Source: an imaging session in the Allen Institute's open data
# A motor cortex neuron that fires after the reward it was meant to earn

A mouse was offered water for activating one neuron in its motor cortex. The neuron was very active, but at the wrong time. It stayed mostly quiet while its activity could bring the water closer, and gave most of its largest bursts after the water had arrived, at about the time the mouse stopped licking. Over half an hour, it earned no more than its resting activity would have.

The surrounding circuit was nonetheless following the task. One neighbour reported movements of the water port within a fifth of a second, and answered its withdrawal far more strongly just after a success. Another fired when the port was near and the mouse had not yet drunk. This patch of cortex carried useful information about the task, while the one cell that could move the port showed no sign of using it.

## The circuit and the experiment

Excitatory neurons in layer 2/3 of motor cortex combine sensory and thalamic input with local activity and drive the output neurons below them. In the whisker region of motor cortex, this layer is a main target of somatosensory cortex (see Goz and Hooks, 2023, eNeuro). A brain-computer interface tests how flexible the arrangement is, by giving one arbitrary cell a new consequence.

Twenty hand-picked neurons in a field 0.8 mm across were imaged about 19 times a second, 125 µm deep in the primary motor cortex of a six-month-old male mouse. That depth is near the top of layer 2/3. Excitatory cells expressed the slow calcium indicator GCaMP6s. Activity is given as ΔF/F, so a value of 1 means a doubling of baseline fluorescence. A "burst" is a rapid rise of at least 1, or at least 1.5 for two dim neighbours.

Each trial began with the water port withdrawing, followed 0.18 s later by a tone. For the next 10 s, fluorescence above a threshold in one cell, the conditioned neuron, stepped the port toward the mouse. Nine steps of about 0.7 mm brought it to the reward position, where a lick released water. That was a hit; running out of time was a miss. The next trial waited until the neuron was quiet. The mouse did 121 trials in about 31 minutes, with about 4 minutes of rest recorded before and 12 after.

Mice usually learn this task within minutes. Across 78 sessions in ten mice, hit rates rose by an average of 23% by trial 40, and the conditioned neuron increased its activity more than its neighbours did (Daie and colleagues, 2026, bioRxiv preprint). This session is an exception.

## 1. The conditioned neuron did no better than it would have at rest

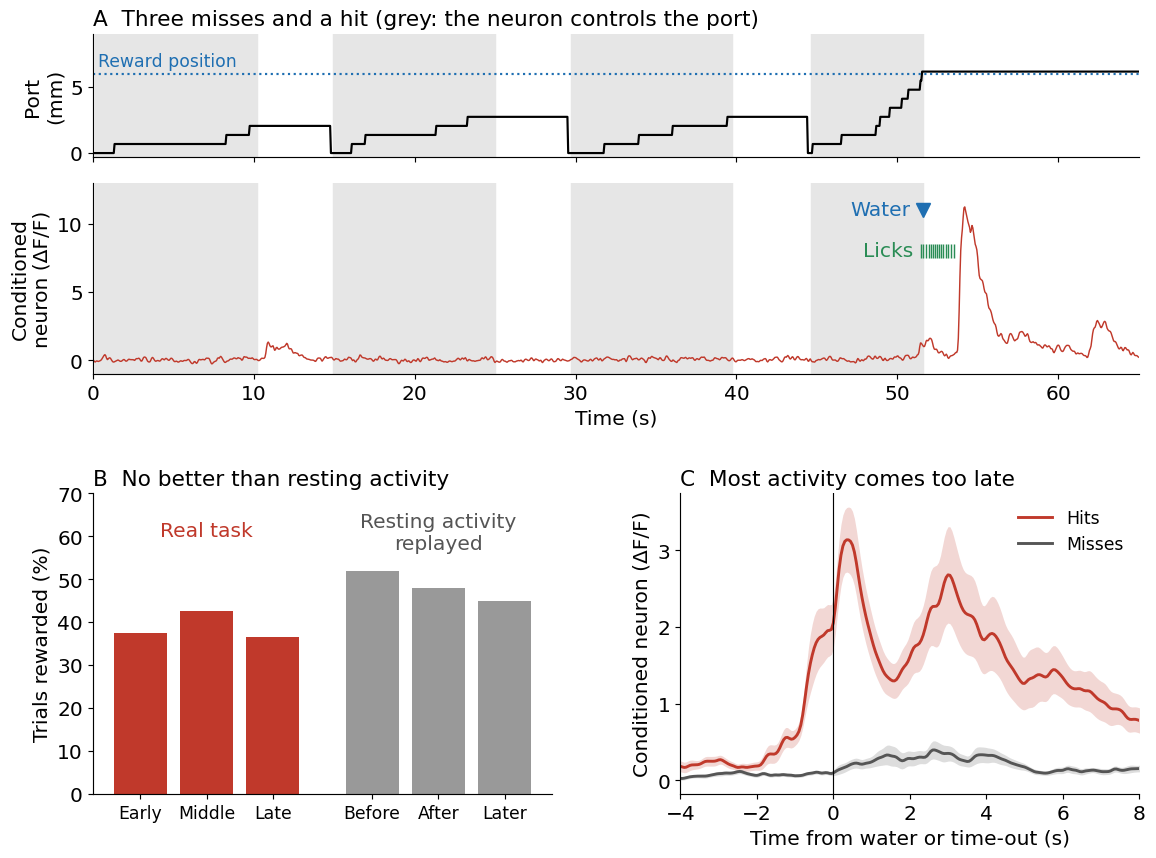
*A: four consecutive trials. B: success in thirds of the session, and the success that three rest recordings would have earned. C: mean activity around the end of a trial. Bands and error bars in all figures are standard errors.*

The neuron earned 47 rewards, 39% of trials, with 15, 17 and 15 in successive thirds of the session. One good stretch, 17 hits in 25 trials, did not last. The cell had no detectable response to the start of a trial, and its mean activity while in control of the port stayed near 0.15 in each third.

Its resting activity would have done at least as well. A model of the port, which reproduced 97% of the real trial outcomes, scored 52% when fed the rest recording from before the task. It scored 48% and 45% on the two from afterwards. These are short recordings, so they do not establish that the task made the cell worse, but they show no sign of skill. The task also grew harder as the cell dimmed, despite repeated retuning of the threshold. At a fixed difficulty the three thirds would have scored 37%, 46% and 46%, still no better than rest.

The feedback was noisy. The threshold typically sat about 0.38 above baseline, only twice the frame-to-frame noise. Half of all port steps, and 84% of those on missed trials, came without a clear calcium transient. The port therefore crept forward even while the cell appeared silent, covering a median of four steps on a miss. Real bursts still mattered: 42 of the 47 hits were preceded by at least a doubling of fluorescence. False leads may have hindered learning, although mice in the published study learned with a threshold as low as the cell's median resting fluorescence.

## 2. Reward was followed by seconds of renewed firing

The six seconds after water made up 15% of task time and held 50% of the neuron's calcium signal. The periods in which it controlled the port made up 53% of the time and held 13%. On 43 of 47 hits its peak after the water exceeded its peak on the way there, with medians of 4.2 and 1.8.

Some of this is built into the task. A hit requires activity, control ends at success, and the indicator fades slowly. Those facts explain part of the first peak in panel C, but they cannot explain the second. Between 2 and 6 s after water, activity averaged 1.8 (median 0.8), against 0.26 after a miss. Bursts that earned nothing, in the task or at rest, had fallen to 0.3–0.5 after a comparable delay. The size of the late activity was also unrelated to the activity that won the reward (rank correlation 0.05). Brain motion, sampled about once a second, accounted for only about 3% of the cell's variance.

The late firing did not build with practice. It was especially strong after several of the first rewards and declined somewhat afterwards. It also had a cost, because trials waited for the cell to fall quiet. It delayed the next trial by an average of 3.4 s after hits, and once by 26 s, against 0.4 s after misses.

Daie and colleagues also saw activity after reward in conditioned neurons, and attributed it to the lingering of activity from late in the trial. In this cell it consisted largely of fresh bursts. The probable source is an existing input, engaged by drinking or its aftermath, that was much stronger than anything the tone could recruit.

## 3. Bursts came as drinking began and again around its end

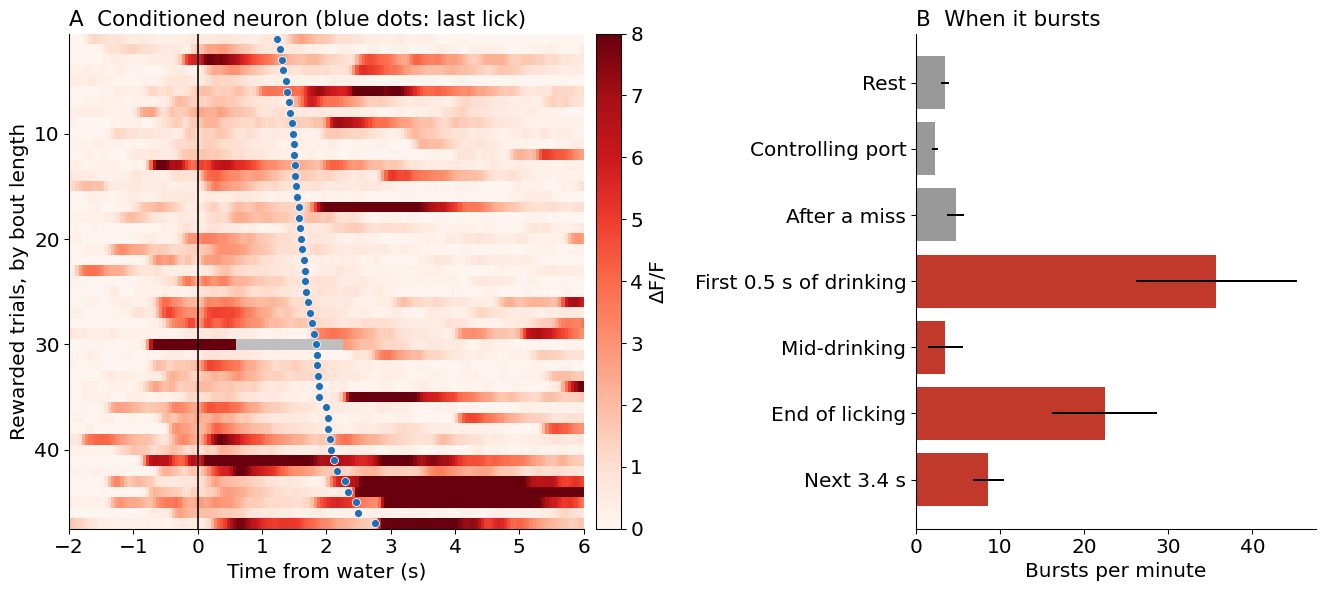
*A: all rewarded trials, with the shortest licking bouts at the top. The grey gap is lost signal. B: burst rates, with the four periods after a reward in red.*

The mouse drank at about seven licks a second and stopped a median of 1.7 s after the water arrived. In the first half second of drinking, the neuron began a fresh burst on 14 of 47 hits, a rate of 36 a minute. At rest, its rate at a comparable delay after a burst was only four a minute. In the middle of the bout the rate fell to 3.5. From 0.15 s before the last lick to 0.6 s after it, it jumped again to 22, and it remained at 8.6 over the next few seconds. The resting rate was 3.6, and the rate while controlling the port was 2.3.

Five of the cell's seven largest bursts in the task fell in that window around the last lick. Fluorescence rose across the last lick by an average of 1.3, against 0.35 when bout lengths were shuffled among trials (p < 0.002). That average owes much to the five longest bouts, and without them it was only 0.4.

The link to the last lick is suggestive rather than settled. Only 13 of 47 bouts ended in a burst, against nine expected from the shuffle (p about 0.05). Bouts were so alike in length that an equal window at a fixed delay, about 2 s after water, caught 10 to 12. On five near misses the mouse licked repeatedly at a dry port, and two of these ended with a burst, hinting that water may not be needed.

Firing at both ends of a drink would suit a cell tied to changes in mouth or face movement, though the first burst could be a response to the water itself. The second might be a release from inhibition when rhythmic licking ends, or be driven by whatever follows, such as swallowing or grooming. Signals that anticipate the start and end of a licking bout are known in the cerebellum (Gaffield and colleagues, 2022, eLife). That such a signal reaches this cell is a guess. If the cell's easiest route to firing does run through drinking, the mouse had little access to it while waiting for water.

## 4. A neighbour reported movement of the port

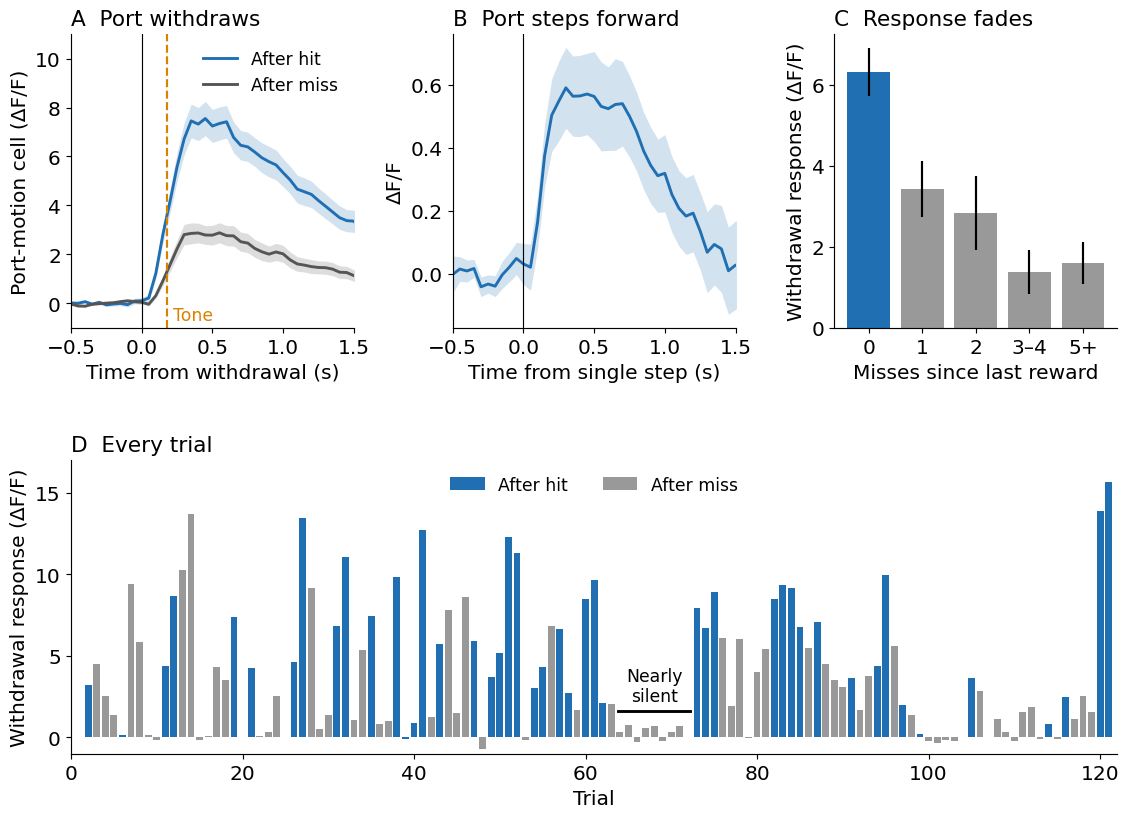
*A and B: the port-motion cell's responses to withdrawal and to single forward steps, on different scales. C and D: the withdrawal response against recent outcomes and across the session.*

One neighbour, called here the port-motion cell, fired at 70% of trial starts. It looks at first like a tone-responsive cell, but it was too early. Its fluorescence began to rise about 0.1 s after the command to withdraw the port and was at half its peak by 0.18 s, when the tone was only beginning.

It also answered the port in mid-trial, when there was no tone. Across 221 isolated forward steps it rose by an average of 0.53, with about one step in six drawing a response above 1. No other cell showed a reliable increase. The cell was 3.5 times as active in the task as at rest.

Its speed suggests sensory drive. In the published version of this task, a pole on the port lets the whiskers feel its approach, so input from somatosensory cortex is a natural candidate. Motor noise, vibration or a quick reflex movement could also be responsible. Whatever the route, news of the port's movement reached this patch of cortex promptly.

The cell had one unexplained habit. It was almost silent between 0.5 and 3.4 s after water, with one burst across all 47 rewards. It then gave nine bursts in the next 0.6 s and stayed active, although no port movement was logged. This could mark the return of whisking after drinking, or an unrecorded event in the apparatus.

## 5. Its response to withdrawal faded as rewards receded

The withdrawal response averaged 6.3 after a hit and 2.4 after a miss. The port travels farther after a hit and starts closer to the face, which may account for much of the difference: single steps, which are always the same size, evoked similar responses after hits and misses. Among misses, however, the withdrawal response was unrelated to how far the port had to travel (rank correlation −0.02). It did decline with the number of misses since the last reward, from 3.4 after one to 1.6 after five or more (p = 0.03).

The cell also passed through spells of near silence. During one losing streak it barely responded for nine trials running, about two and a half minutes, a run longer than the outcomes alone would predict (p < 0.001). It returned at full strength after two rewards. Its two responses tended to vary together: single steps evoked 0.74 on trials when it had answered the withdrawal, and about 0.2 when it had not.

Bleaching cannot explain this, since the two largest responses came on the last two trials. The brain's position showed no unusual shift during the silent run. Nor had the whole circuit stopped responding, because another cell still marked the trial start at about three quarters of its usual strength.

A plausible mechanism is a slowly changing state that sets how much of the port's movement reaches this cell. That could be arousal acting within cortex, or simply where the mouse holds its whiskers. Neither pupil nor whiskers were available to decide. Once the previous outcome was allowed for, the response did not predict whether the coming trial would be a hit (p = 0.5).

## 6. Two slower cells quietened once the mouse had drunk

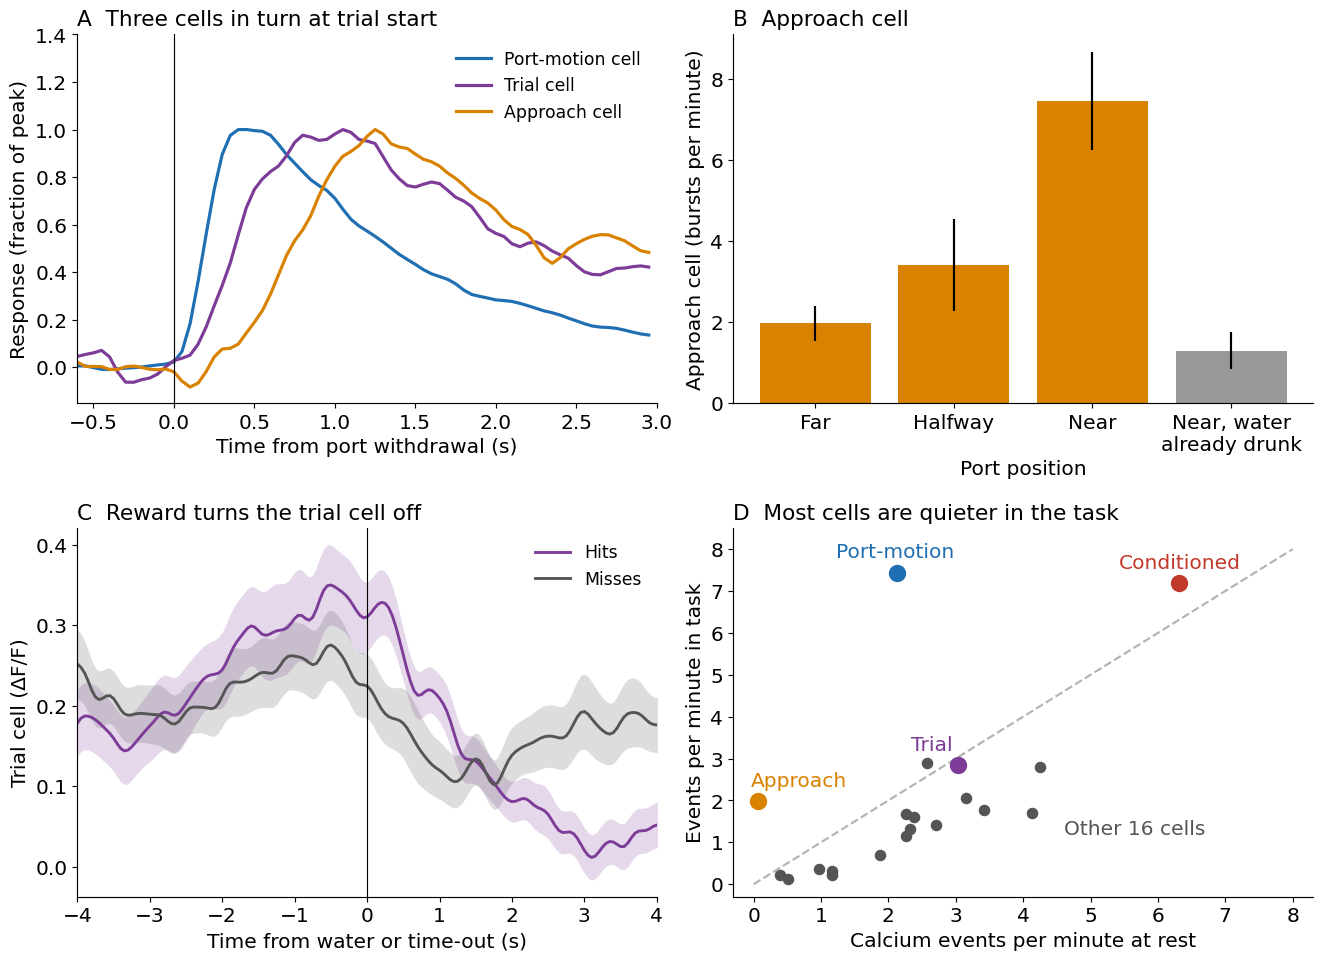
*A: mean trial-start responses, scaled to their peaks. B: the approach cell's bursts by port position. C: the trial cell after hits and misses. D: calcium events in every cell, including events smaller than bursts.*

Two more cells followed the port-motion cell at trial start, reaching half their peaks at 0.38 and 0.70 s. The order need not mean that one drives the next.

The slower of the two, the approach cell, was almost exclusive to the task. It produced 62 clear calcium events there and one in over 15 minutes of rest. After its opening response, it burst 2.0 times a minute while the port was within three steps of its start, and 7.5 times a minute once the port had come five steps or more. Elapsed time does not explain this: 38 bursts occurred with the port near, where time in the trial predicted 20. About two in five of them came in the pause after a miss, when water could no longer be earned.

Nearness alone was not enough either. After the mouse had drunk, the port stayed at its closest, yet the rate fell to 1.3 a minute. The cell seems to signal a port that is close and not yet drunk from. Expectation and the movements that go with it cannot be separated here. Away from recorded licks the contrast shrank to 4.9 against 2.0, and this cell was more closely associated with brain motion than any other. Preparing to lick, or licking at air, is a plausible cause.

The other, the trial cell, was modest but dependable, rising at 86% of trial starts. It stood at 0.33 just before water and fell to 0.03 three seconds afterwards. After a miss it dipped only briefly and was back at 0.17. It behaves like a cell that is active while the animal is still seeking water.

In the main run of trials these two cells were correlated at 0.44, against at most 0.21 at rest, although an initial run of 19 trials showed no such coupling. The conditioned neuron stood apart. Its correlations with the three task-following neighbours in the main run lay between −0.06 and 0.04.

## 7. Most other cells were little engaged, and quieter than at rest

Trial events, port position and licking predicted 14–22% of the variance on held-out trials in each of the four cells described so far. In the other 16, the median was under 2%.

Drinking did brighten 13 of the 20 cells, but outside the conditioned neuron much of that was a signal common to the whole field. With the common signal removed, five to seven neighbours kept a small rise, at most about a tenth of the conditioned neuron's. The shared brightening probably comes largely from the surrounding mesh of axons and dendrites, though weak shared firing would look the same.

The 16 were alive and active, but 15 of them produced fewer calcium events in the task than at rest, averaging 1.3 against 2.2 a minute. The difference was smaller against the opening rest period alone (1.8 a minute, 12 of 16 cells), so slow changes over the session may contribute. Increased inhibition during engagement, sparing a few strongly driven cells, would produce this pattern. So would the selection of cells that happened to look active at rest.

## What this session does and does not show

Each cell type described here is a single neuron in one mouse, and 20 chosen cells give no estimate of how common such neurons are. Their positions and the animal's training history were not available.

One feature of the experiment is unresolved. The apparatus issued a command for 1–5 s of blue light at every time-out and 2.2 s after every reward, and the mouse had received injections whose contents are not recorded. Whether light reached the cortex during the task is unknown. The field dimmed slightly at time-outs, but the port stopped then too. The command coincides with the conditioned neuron's second peak but cannot by itself explain it, because ten of the late bursts began before the command and misses brought no comparable firing. An intended effect on learning cannot be excluded.

What the session does show is that feedback about the port, signals related to approaching water, and a vigorously active target cell can coexist in one patch of motor cortex without detectable learning. A reasonable hypothesis is that learning depends on when a neuron's existing inputs can drive it. Here the strongest drive arrived after the reward.

